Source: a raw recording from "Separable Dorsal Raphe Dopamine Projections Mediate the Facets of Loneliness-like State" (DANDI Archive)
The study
The authors image central amygdala neurons in freely moving DAT-Cre mice whose dorsal raphe dopamine neurons express the red-light-gated channel ChrimsonR or tdTomato as a control. They ask how this dopamine input and social isolation affect the way amygdala neurons represent social and non-social stimuli. Sessions were run group-housed, with or without red light, and after 24 h of isolation.

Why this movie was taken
It is one of many sessions; nobody chose it for what it shows. Male C392 (ChrimsonR, subordinate rank), isolated for 24 h, red light off, in a three-chamber arena. Neurons express GCaMP7f (brighter when active), seen by one-photon miniature microscope through a GRIN lens. Left: spatially filtered fluorescence. Right: each pixel minus its 25th percentile in this clip, lightly smoothed. An outer ring is the lens rim and can flicker with motion; dark halos round active cells come from the filter. The authors had already motion-corrected the movie. The clip is 200 frames, 0 to 59.7 s, about 0.3 s apart, each averaging 6 raw frames. It starts 6.9 min into a 16 min recording, by protocol with the juvenile mouse and object present; approach times are not given. Scale is not recorded; orientation may be rotated or mirrored.

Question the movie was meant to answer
Does the activity of central amygdala neurons change during this minute, and if so where and when?

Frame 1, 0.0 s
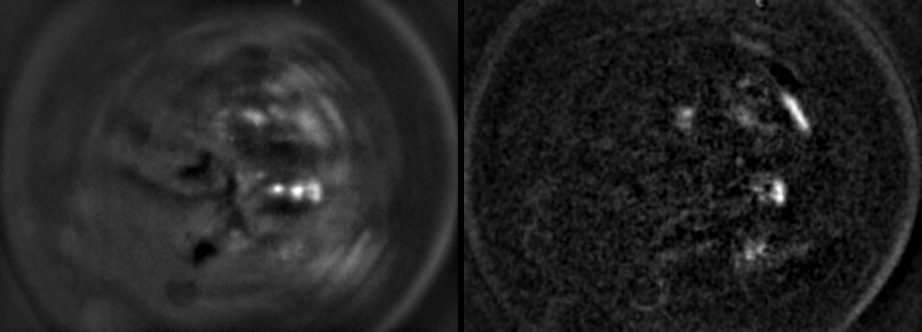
The central amygdala is a largely GABAergic nucleus whose neurons inhibit one another and send output to the hypothalamus, brainstem and extended amygdala, helping turn salient events into approach, avoidance and arousal. Dorsal raphe dopamine neurons send axons into it; with the red light off, ChrimsonR is not being driven, so any dopamine here would come from the mouse's own activity after 24 h alone. When a neuron fires, calcium enters through voltage-gated channels and GCaMP7f brightens, then fades over a fraction of a second to seconds as calcium is cleared. The movie can therefore show which neurons join in, and when, while a juvenile and an object are available, but not what the mouse is doing.

At this moment a small subset is already above its own low baseline. The strongest is a neuron near the lens margin, probably stretched into a streak by off-axis lens aberration; its adjoining dark patch is probably the filter's halo. One end of a compact row of bright cells is also raised, with weaker signals in a few others. The rest of the row is bright mainly in the filtered view, so its brightness may be steady calcium or indicator level. Dark branching forms are probably blood vessels; much of the remaining tissue shows no resolvable active cells.

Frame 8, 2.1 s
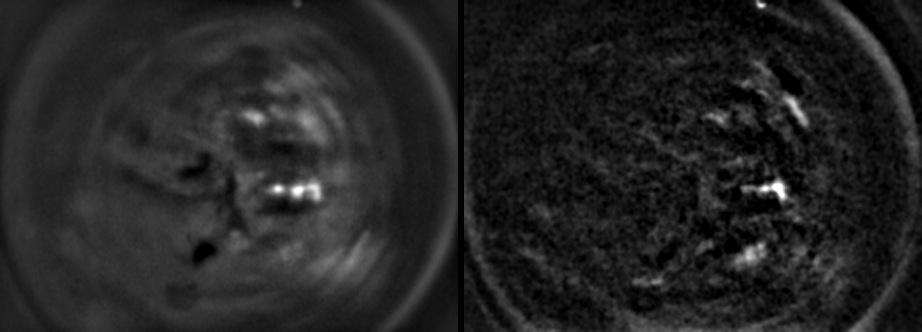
The active subset is thinning rather than growing. The neuron at the lens margin loses much of its GCaMP7f signal over about two seconds, in small steps with no fresh rise. That is what you would expect if its firing had dropped or stopped before or around the start of the clip, leaving pumps and exchangers to clear its calcium while the indicator lets go. A small, weakly raised cell nearer the centre of the field also fades, by about 1.2 s.

The cell at the end of the bright row and the group on the far side of it from the fading neuron stay raised throughout. Sustained or repeated firing probably holds their calcium up, so these neurons are not rising and falling as one population. The row's apparent spread at 2.1 s is not convincing recruitment: vessel edges and background texture shift in the same frame, pointing to slight brain movement or refocusing.

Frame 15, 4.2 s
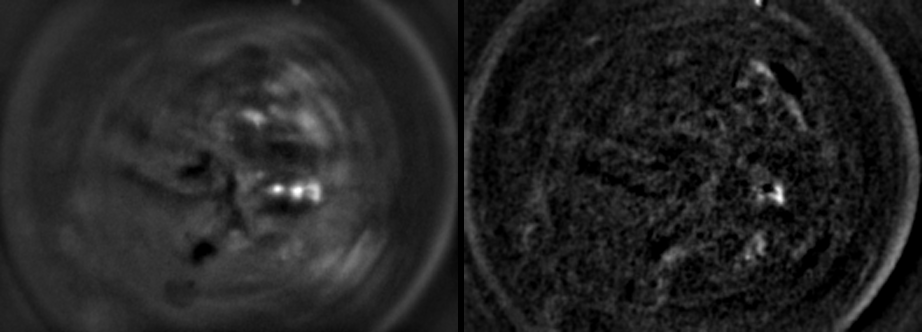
A blurred neuron outside the fading one responds briefly while the earlier active subset keeps shrinking. Its diffuse GCaMP7f band, beyond the marginal neuron, is absent at 2.1 s, clear by 2.4 s, strongest at 2.7 s and down to about half by 3.6 s. An abrupt rise followed by a fade over about a second fits a short burst in an out-of-focus cell, and its time course does not follow that of the vessel edges, so a background shift is a poor explanation.

The neuron at the lens margin drops further, to a faint streak by 4.2 s. Calcium clearance without renewed strong firing would explain this slow tail, though GCaMP7f cannot rule out occasional spikes.

The group on the far side of the row, steady until about 3.0 s, then weakens. Its firing may have eased, but its shape also changes as vessel edges and the lens rim stand out more, so tissue movement or refocusing probably accounts for part of the loss. The end cell of the row remains clearly raised, if less extensively, which suggests continuing activity there. Signal along the rest of the row reappears at 3.0 s and is gone again by 3.9 s, too unstable to count as recruitment.

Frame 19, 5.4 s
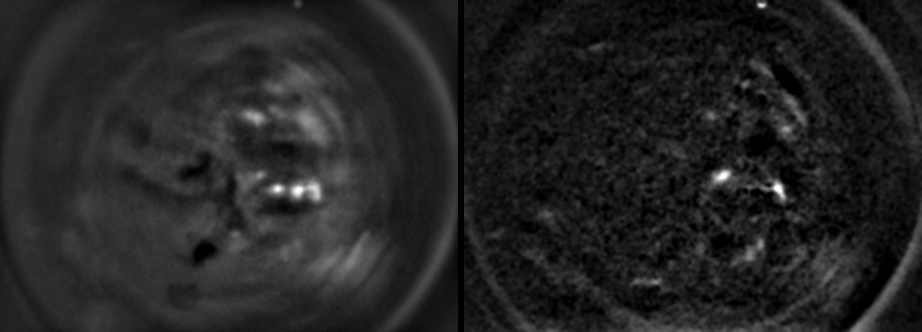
A newly active neuron joins the small active subset with the sharpest recruitment so far. It lies just beyond the bright row, at the end nearer the branching vessels and opposite the persistently raised cell. Its GCaMP7f signal is at most marginal at 4.8 s, clear at 5.1 s and strong at 5.4 s. Such a quick rise fits calcium entry during a burst of spikes. The tissue or focus also shifts at 5.4 s, which may exaggerate the last step, but the rise began before that.

The end cell stays raised, so its activity probably continues, and the group beyond the row remains weakly raised. A small spot near the inner end of the marginal neuron's streak also strengthens from 4.8 s, possibly a second, weaker response. Diffuse brightening at the lens margin beyond that group appears only with the 5.4 s shift, so it is not yet evidence of firing.

Staggered changes suggest selective rather than population-wide drive; the input is unknown.

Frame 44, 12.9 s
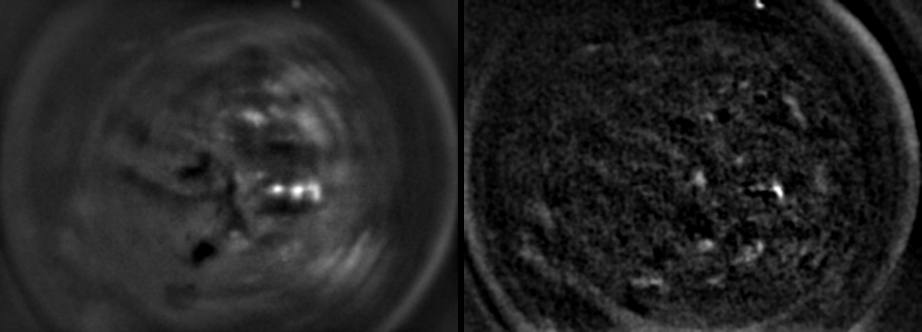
Activity overlaps between neurons as it passes along, rather than spreading through the field. The neuron beyond the bright row proves transient: its GCaMP7f signal fades from 6.6 s, is still at about 40% of its peak at 7.8 s and is nearly gone by about 10 s, as expected when calcium is cleared after a short burst. Meanwhile the neuron at the lens margin, still fading at 5.4 s, fires again: it jumps at 5.7 s and is strongly active by 6.6 s. Its fast rise and slow fade to a faint trace by 12.9 s fit a burst, perhaps with some later spikes.

A neighbouring streak, lying nearly end to end with it, is faint at 7.2-7.8 s, strongest at about 9.0 s and almost gone by 12.9 s. Its later timing suggests a second neuron, though both are blurred by the lens edge, and it rises while the first is still bright. A small cell inward of them brightens briefly around 7.2-7.8 s.

The end cell of the row hardly changes. Its narrow shape and thin tail shift with the tissue, but its brightness stays raised throughout, so sustained firing remains a reasonable reading. New spots at 12.9 s accompany stronger vessel and rim edges, so movement may explain some of them.

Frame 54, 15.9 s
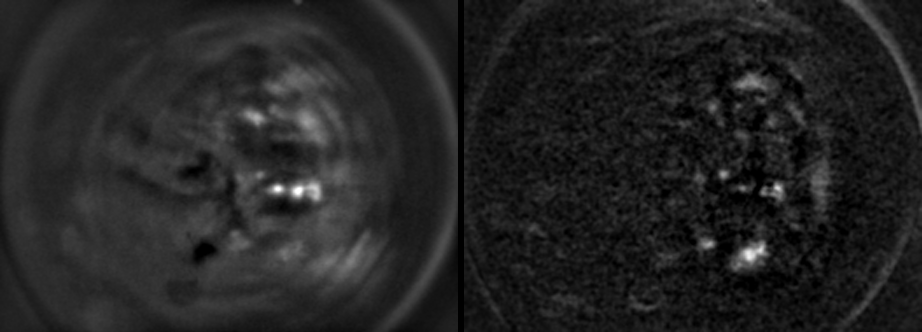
Several groups of neurons now become active in overlapping succession, the broadest recruitment so far. Beyond the row's raised end cell, a blurred source near the lens margin goes from faint at 12.9 s to clear by 13.5 s, then slowly weakens but stays raised at 15.9 s. This fits a burst in one or more out-of-focus neurons, with calcium then clearing. On one side of the row, another source emerges by 13.8 s and persists, a compact cell nearby peaks around 15.0 s, and an oblique streak fades. Just beyond the row's inner end, the neuron that burst at 5.4 s fires again: absent at 13.8 s, it is clear by 14.4 s, peaks at 14.7 s and is still raised at 15.9 s. On the opposite side, a cluster strengthens to its brightest at about 15.3-15.9 s, probably through continued or added firing.

I earlier suspected movement behind the new spots at 12.9 s; this cluster and its small neighbour outlast the vessel-edge signal, so their activity is probably real. The row's brief linear extension at 13.8-14.4 s is still best read as movement. Shared excitation or release from local inhibition could explain the overlap, but neither is visible.

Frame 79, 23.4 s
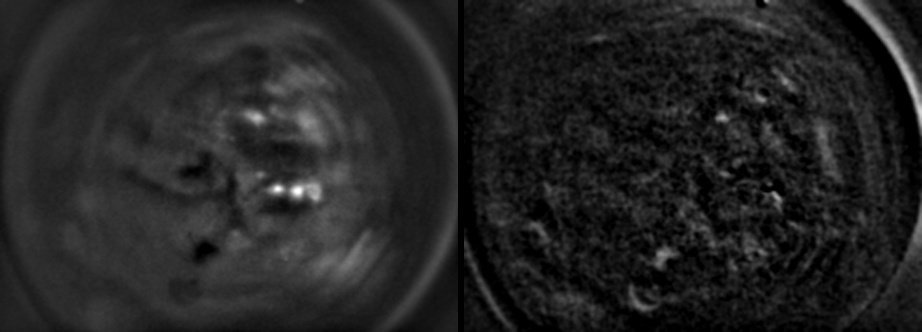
The broad activity of 15.9 s subsides, and a few single neurons take over in sequence. The cluster on one side of the row dims steadily from 16.5 s to a faint remnant by 23.4 s, while the blurred marginal source is down to about 40% at 18.3 s and about 20% at 20.4 s. Both declines fit falling firing followed by calcium clearance.

Meanwhile a compact neuron across the row switches on at 16.8 s, stays strong until about 21.6 s and is still weakly raised at 23.4 s. A cell at the row's own inner end peaks near 18.3-18.6 s, and its neighbour just beyond, the one that fired at 5.4 and 14.7 s, rises again to a peak near 19.8 s. The tissue shifts at 18.3 s, but similar shifts at 21.0 and 23.4 s do not brighten the inner cell, so it was probably firing. Such staggering suggests cell-specific inputs, though local inhibition could contribute.

The row's end cell becomes a crescent beside a dark gap whenever the tissue shifts, but its brightness also falls lastingly from about 16 to 23 s while the middle of the row barely changes, so sustained firing there has probably tapered off. Two weak marginal responses appear late: the streak that burst at 9.0 s is clear again by 22.8 s, and a diffuse band in the place of the one seen at 2.4 s by 23.1 s.

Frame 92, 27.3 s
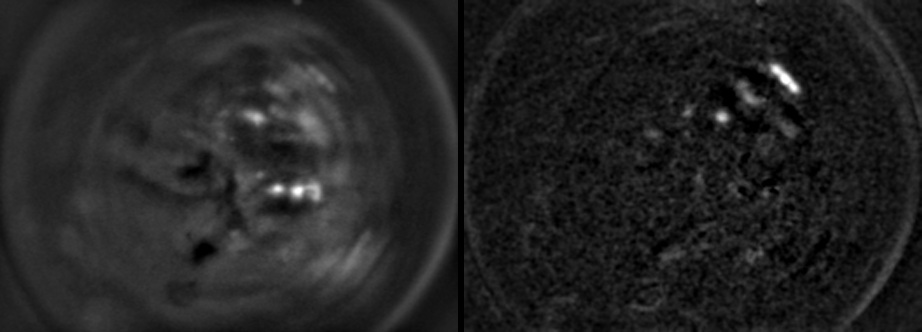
A localized group of neurons becomes active on the far side of the row from the vessels' lower branch, while most of the field stays quiet. A streak-shaped neuron toward the lens margin is only faint at 25.2 s, clear by 26.1 s and strongest by 27.3 s, as expected if repeated spikes load calcium faster than it is cleared. Its rise begins while the tissue is displaced and continues as the rim and vessel edges settle, so movement alone cannot explain it. An adjacent inward source strengthens by 26.7 s, and a weaker streak beside it is clearer by 27.3 s. Shared input could recruit such neighbours, but blurred or scattered light from one cell could contribute.

The compact neuron further inward flares at 24.6 s, dims by 26.1 s and rises again, possibly two bursts, though both peaks coincide with a steadier image. The marginal streak of 23.4 s fades gradually, consistent with a weak response ending. The end cell's crescent disappears as the tissue settles, supporting movement as its source.

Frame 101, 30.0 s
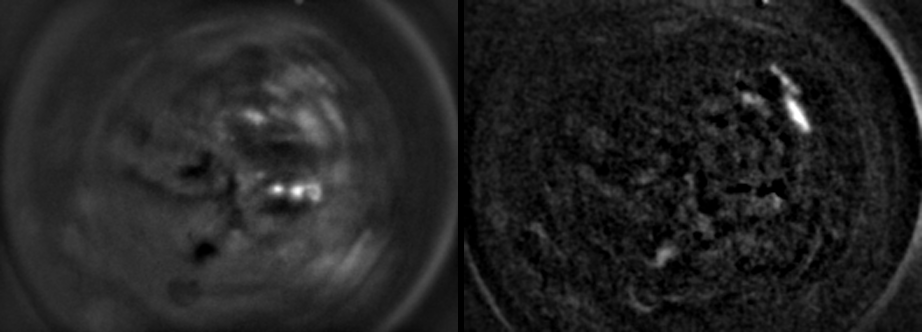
A neighbouring neuron along the lens margin bursts while the first leader is still fading, again in sequence rather than by spread. The streak-shaped neuron that led at 27.3 s declines to a little over half its signal by 30.0 s, consistent with its firing easing and calcium being cleared; it looks thin beside its neighbour but is not silent. The next streak along goes from absent at 27.6 s to faint at 27.9-28.2 s and very bright by 28.8 s, peaking at about 29.1 s while its neighbour is already declining. It occupies the same place as the marginal neuron that burst at 6.6 s, so it is probably the same cell. Such a steep rise fits a strong burst, and a bright signal through 29.4 s suggests further spikes or slow indicator decay. Opposite time courses show these are separate cells, not one blurred source. Staggered inputs could produce this order; mutual inhibition is possible but untested here.

The adjacent inward source persists to 29.1 s and then weakens, and the compact neuron further inward is lost by 28.2 s. The patch near the lower vessel appears only with the tissue shift at 30.0 s, so it is not yet evidence of firing.

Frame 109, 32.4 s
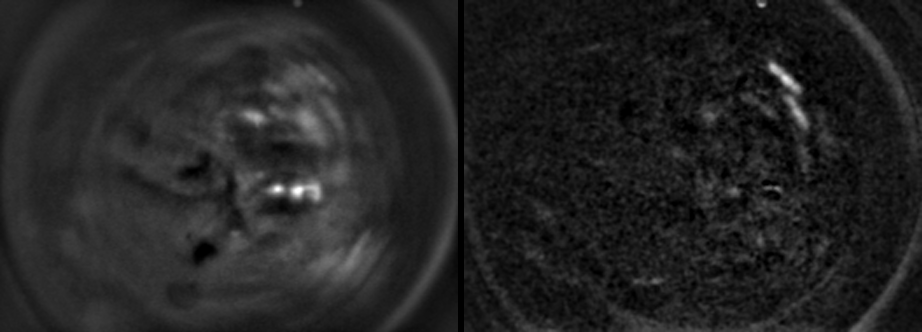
The two neighbouring neurons at the lens margin exchange the lead again, with both still raised. The one that burst at 28.8 s fades steadily from 30.0 to 32.4 s, to about half its peak, as expected once strong firing stops and calcium is cleared over seconds. The neuron that led at 27.3 s declines slowly to about half its own peak by 31.5 s, then climbs from 31.8 s and is clearly brighter at 32.1-32.4 s, probably from renewed spiking. The climb starts before the tissue settles at about 32.1 s, and its neighbour keeps fading through that settling, so a general focus change is a poor explanation. Separate inputs could explain the order.

Outside them, a diffuse band brightens at 31.8-32.1 s where bands appeared at 2.4 and 23.1 s, and fades by 32.7 s. It is probably a brief response of the same out-of-focus cell, though less certain because the tissue is settling.

The patch near the lower vessel and the row's end-cell crescent largely vanish as the tissue settles, supporting movement as the source of the patch and of the crescent's shape. The inward source weakens too, so movement may have contributed to its earlier signal.

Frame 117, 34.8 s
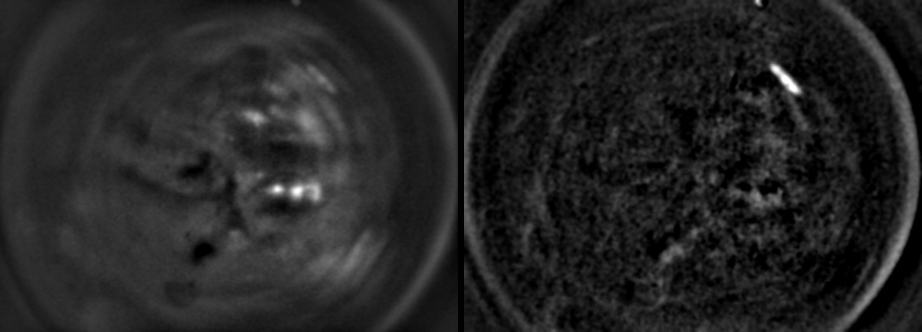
The neuron that regained the lead at the lens margin now fires more strongly, while its neighbour falls nearly silent. Its GCaMP7f signal climbs from 32.4 s to a bright streak by 33.3-33.6 s and stays high at 34.8 s, probably because repeated spikes bring calcium in about as fast as it is cleared. The neighbour fades throughout to a faint trace, the slow tail of its earlier burst. The rise begins before the tissue shift that is obvious from 33.9 s, which supports the renewed firing suggested at 32.4 s.

A compact neuron further inward responds briefly, strongest at 33.3 s and lost by 34.5 s, and the cell at the row's inner end brightens around 33.3-33.6 s. Their near-coincidence could reflect shared input, though the later shift may hasten their apparent loss. The patch by the lower vessel and the dark-edged pattern in the row return with that shift, so they are probably movement, not recruitment.

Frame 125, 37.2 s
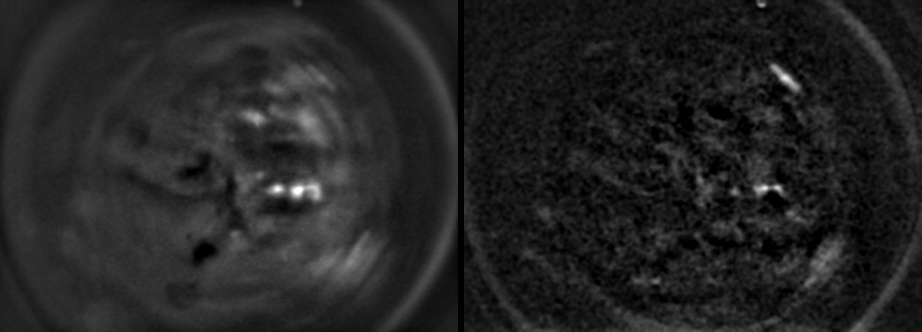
Activity shifts across the row: a neuron at the lens margin on the side of the vessels' lower branch switches on as the previous leader winds down. Its GCaMP7f signal is absent at 35.1 s, clear by 35.7 s and strongest around 36.0-36.3 s, a steep rise that fits calcium entry during a burst. It stays bright at 36.3 s, when the vessel patch and row pattern have largely settled, so movement is a poor explanation. By 36.9 s it is fading, probably as calcium is cleared; its broader, hazier shape at 37.2 s coincides with a new tissue shift and does not show that a neighbour joined.

The earlier leader fades gradually but remains raised, as expected if its firing eases. A cell at the row's inner end brightens slightly at 35.7-36.0 s, possibly a weak response. The sharp row signal at 36.9-37.2 s, with its dark gap now on the opposite side, probably reflects movement in another direction. Separate inputs could explain the handover; inhibition between these distant cells is untested.

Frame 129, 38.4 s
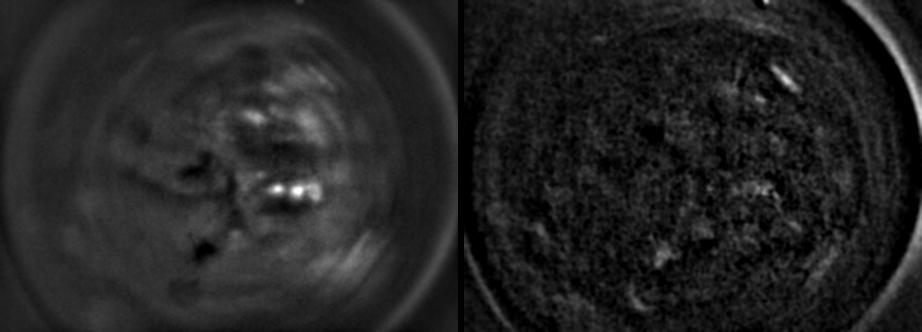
The active subset winds down, with no convincing recruitment. The neuron that switched on at 35.7 s, at the lens margin on the lower-vessel side, stays hazy through 37.5 s, then weakens to a thin trace by 38.4 s. This fits a burst that has ended, its calcium being pumped out and GCaMP7f unbinding over about two seconds, although movement probably affects the last steps. The earlier leader across the row declines much more slowly and remains the clearest active cell, so occasional spikes probably still top up its calcium. These different decay rates suggest the two cells are not following a single common drive.

The row's sharp signal breaks up by 38.1 s as the lens rim brightens, again pointing to movement rather than a change in firing. A small spot inward of the earlier leader emerges at 38.1-38.4 s and could be a weak response. Like the returning patch near the lower vessel and the arc beyond it, though, it appears during this shift, so none yet counts as firing.

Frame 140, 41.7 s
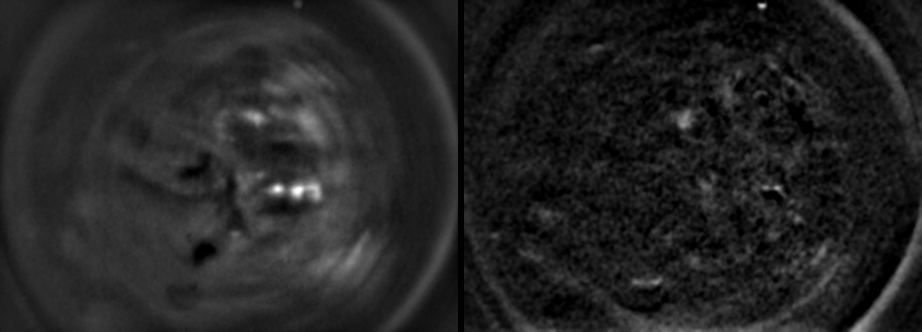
Activity moves inward: the long-active neuron at the lens margin finally winds down and a compact neuron much nearer the vessels switches on. The marginal cell's streak fades through 40.5 s, is a broken trace by 41.1 s and can no longer be picked out at 41.7 s. Its slow decline across several changes in tissue position fits firing that tapers off while calcium is cleared, although the shift at 41.7 s may hide the last of the signal.

The new neuron, at the inner end of the bright group on the same side of the row, is at most marginal at 40.5 s, clear by 41.1 s and stronger at 41.7 s. It emerges as the surrounding vessel and background pattern settles, so a burst of spikes is more likely than movement.

The small spot inward of the marginal cell brightens during the 39.6-40.5 s shift and nearly vanishes at 41.1 s, so it remains unproven as firing. The lower-vessel patch and the row's end-cell signal again follow movement.

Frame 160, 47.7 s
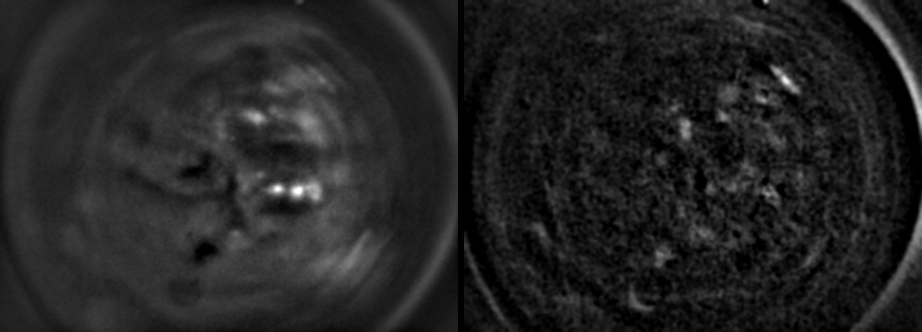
Activity returns to the lens margin while the compact neuron nearer the vessels drops back only partly. That neuron peaks at 42.6 s and is much weaker by 43.8 s, although the tissue is similarly displaced at both times, so its burst has probably eased. It recovers by 44.4 s and stays clearly raised through 47.7 s, at well over half its peak, so some firing probably continues.

The streak-shaped neuron that led at 27.3 and 34 s is indistinct at 42.6 s, clear at 43.8 s and very bright at 44.7 s, a rise that fits renewed spiking. It dims to about half by 45.6 s, holds level to 47.4 s and brightens again at 47.7 s. The steady level between suggests weak continued firing or slow clearance, and the sharp new step probably marks a second burst, although the tissue shifts at that moment and may exaggerate it.

Between it and the compact neuron, the cell that was active at 16.8-27 s flares at 46.8 s and is much weaker by 47.7 s, probably a brief response. The row's changing line and the patches near the lower vessel still follow movement.

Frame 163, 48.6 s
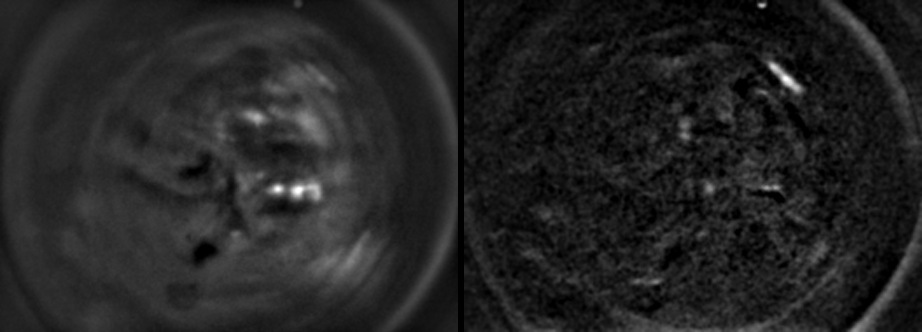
One neuron at the lens margin fires again while most of the field stays quiet. Its GCaMP7f streak climbs in about half a second, from 47.4 to 48.0 s, and then holds nearly level at 48.6 s, probably because repeated spikes bring in calcium about as fast as it is cleared. The signal survives while the rim displacement weakens, the lower-vessel patches vanish and the row's pattern changes, so changing focus cannot explain it and renewed spiking is the better reading. The dark strip beside it is more likely the filter's halo or movement than inhibition of a neighbour.

The compact neuron nearer the vessels is still raised at 48.3 s and weaker at 48.6 s, consistent with firing that eases and calcium that is being cleared. A cell at the row's inner end becomes clearer at 48.6 s, possibly a weak response, but it coincides with a new shift. The lower-vessel patches peak at 48.0 s and then largely vanish, again following movement.

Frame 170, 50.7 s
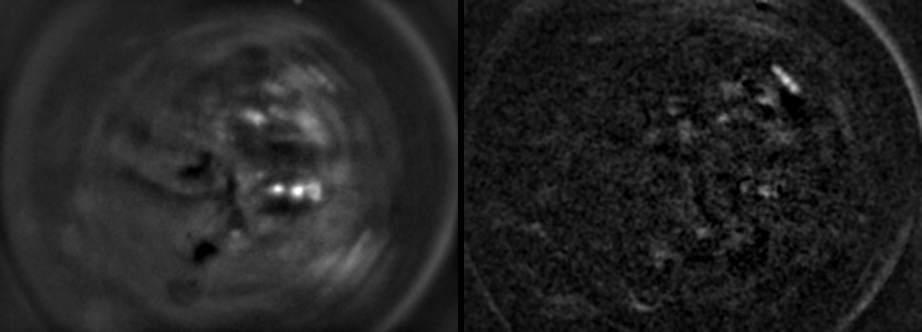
A second, more peripheral source joins briefly while the leading neuron at the lens margin begins to wind down. The leader's GCaMP7f streak stays very bright through 49.2 s, then dims and thins by 50.7 s, probably because its firing has eased and calcium clearance now outpaces entry; some spikes may continue.

Farther out, a long, faint streak is absent at 49.2 s, present by 49.8 s, and fades to a trace by 50.7 s. This quick rise and slower decay, while the neighbouring leader only declines, fits a short burst in a separate cell, probably strongly blurred by the lens edge.

Inward of the leader, a small cell brightens by 49.8-50.1 s and weakens by 50.7 s, possibly sharing input with the peripheral source. A spot beside the leader also strengthens from 50.1 s, but the row's line breaks into spots from 50.4 s as the tissue shifts, so its persistence is less certain evidence of firing.

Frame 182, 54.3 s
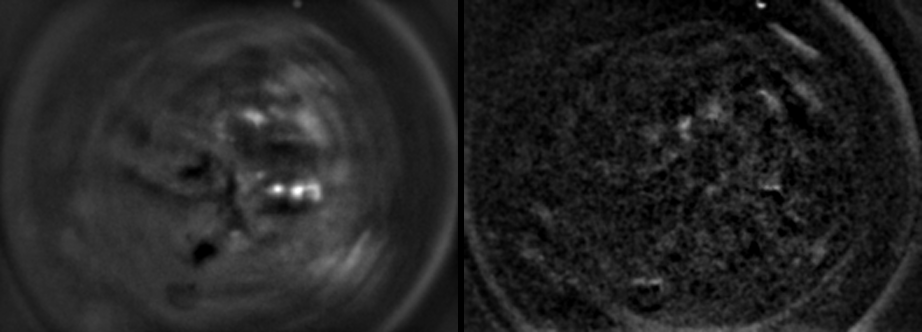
Activity spreads outward and inward again, with at least two newly active sources as the leading marginal neuron winds down. Its GCaMP7f streak fades to a thin trace by 52.5 s, consistent with reduced firing and calcium clearance. Farther toward the rim, a long streak is faint at 51.3 s, clear by 51.9 s and bright at 52.5-53.7 s, then dims by 54.3 s. Its rise opposes the leader's fall and begins before the later rim displacement, so a burst in a separate, blurred cell is likely.

The compact neuron nearer the vessels that was active at 41.7 s brightens again by 51.9 s and is weaker by 54.3 s. Its neighbour is clearest at 53.1 s. The overlap could reflect shared excitation, though movement may alter the later brightness.

A broader streak, just outside the old leader's position, appears at 52.8-53.1 s and stays nearly level to 54.3 s while the rim signal swings up and down. That independence makes a neighbouring cell's response more likely than movement, though it is strongly blurred. The lower-vessel patch and the row's flattened end-cell signal again follow movement.

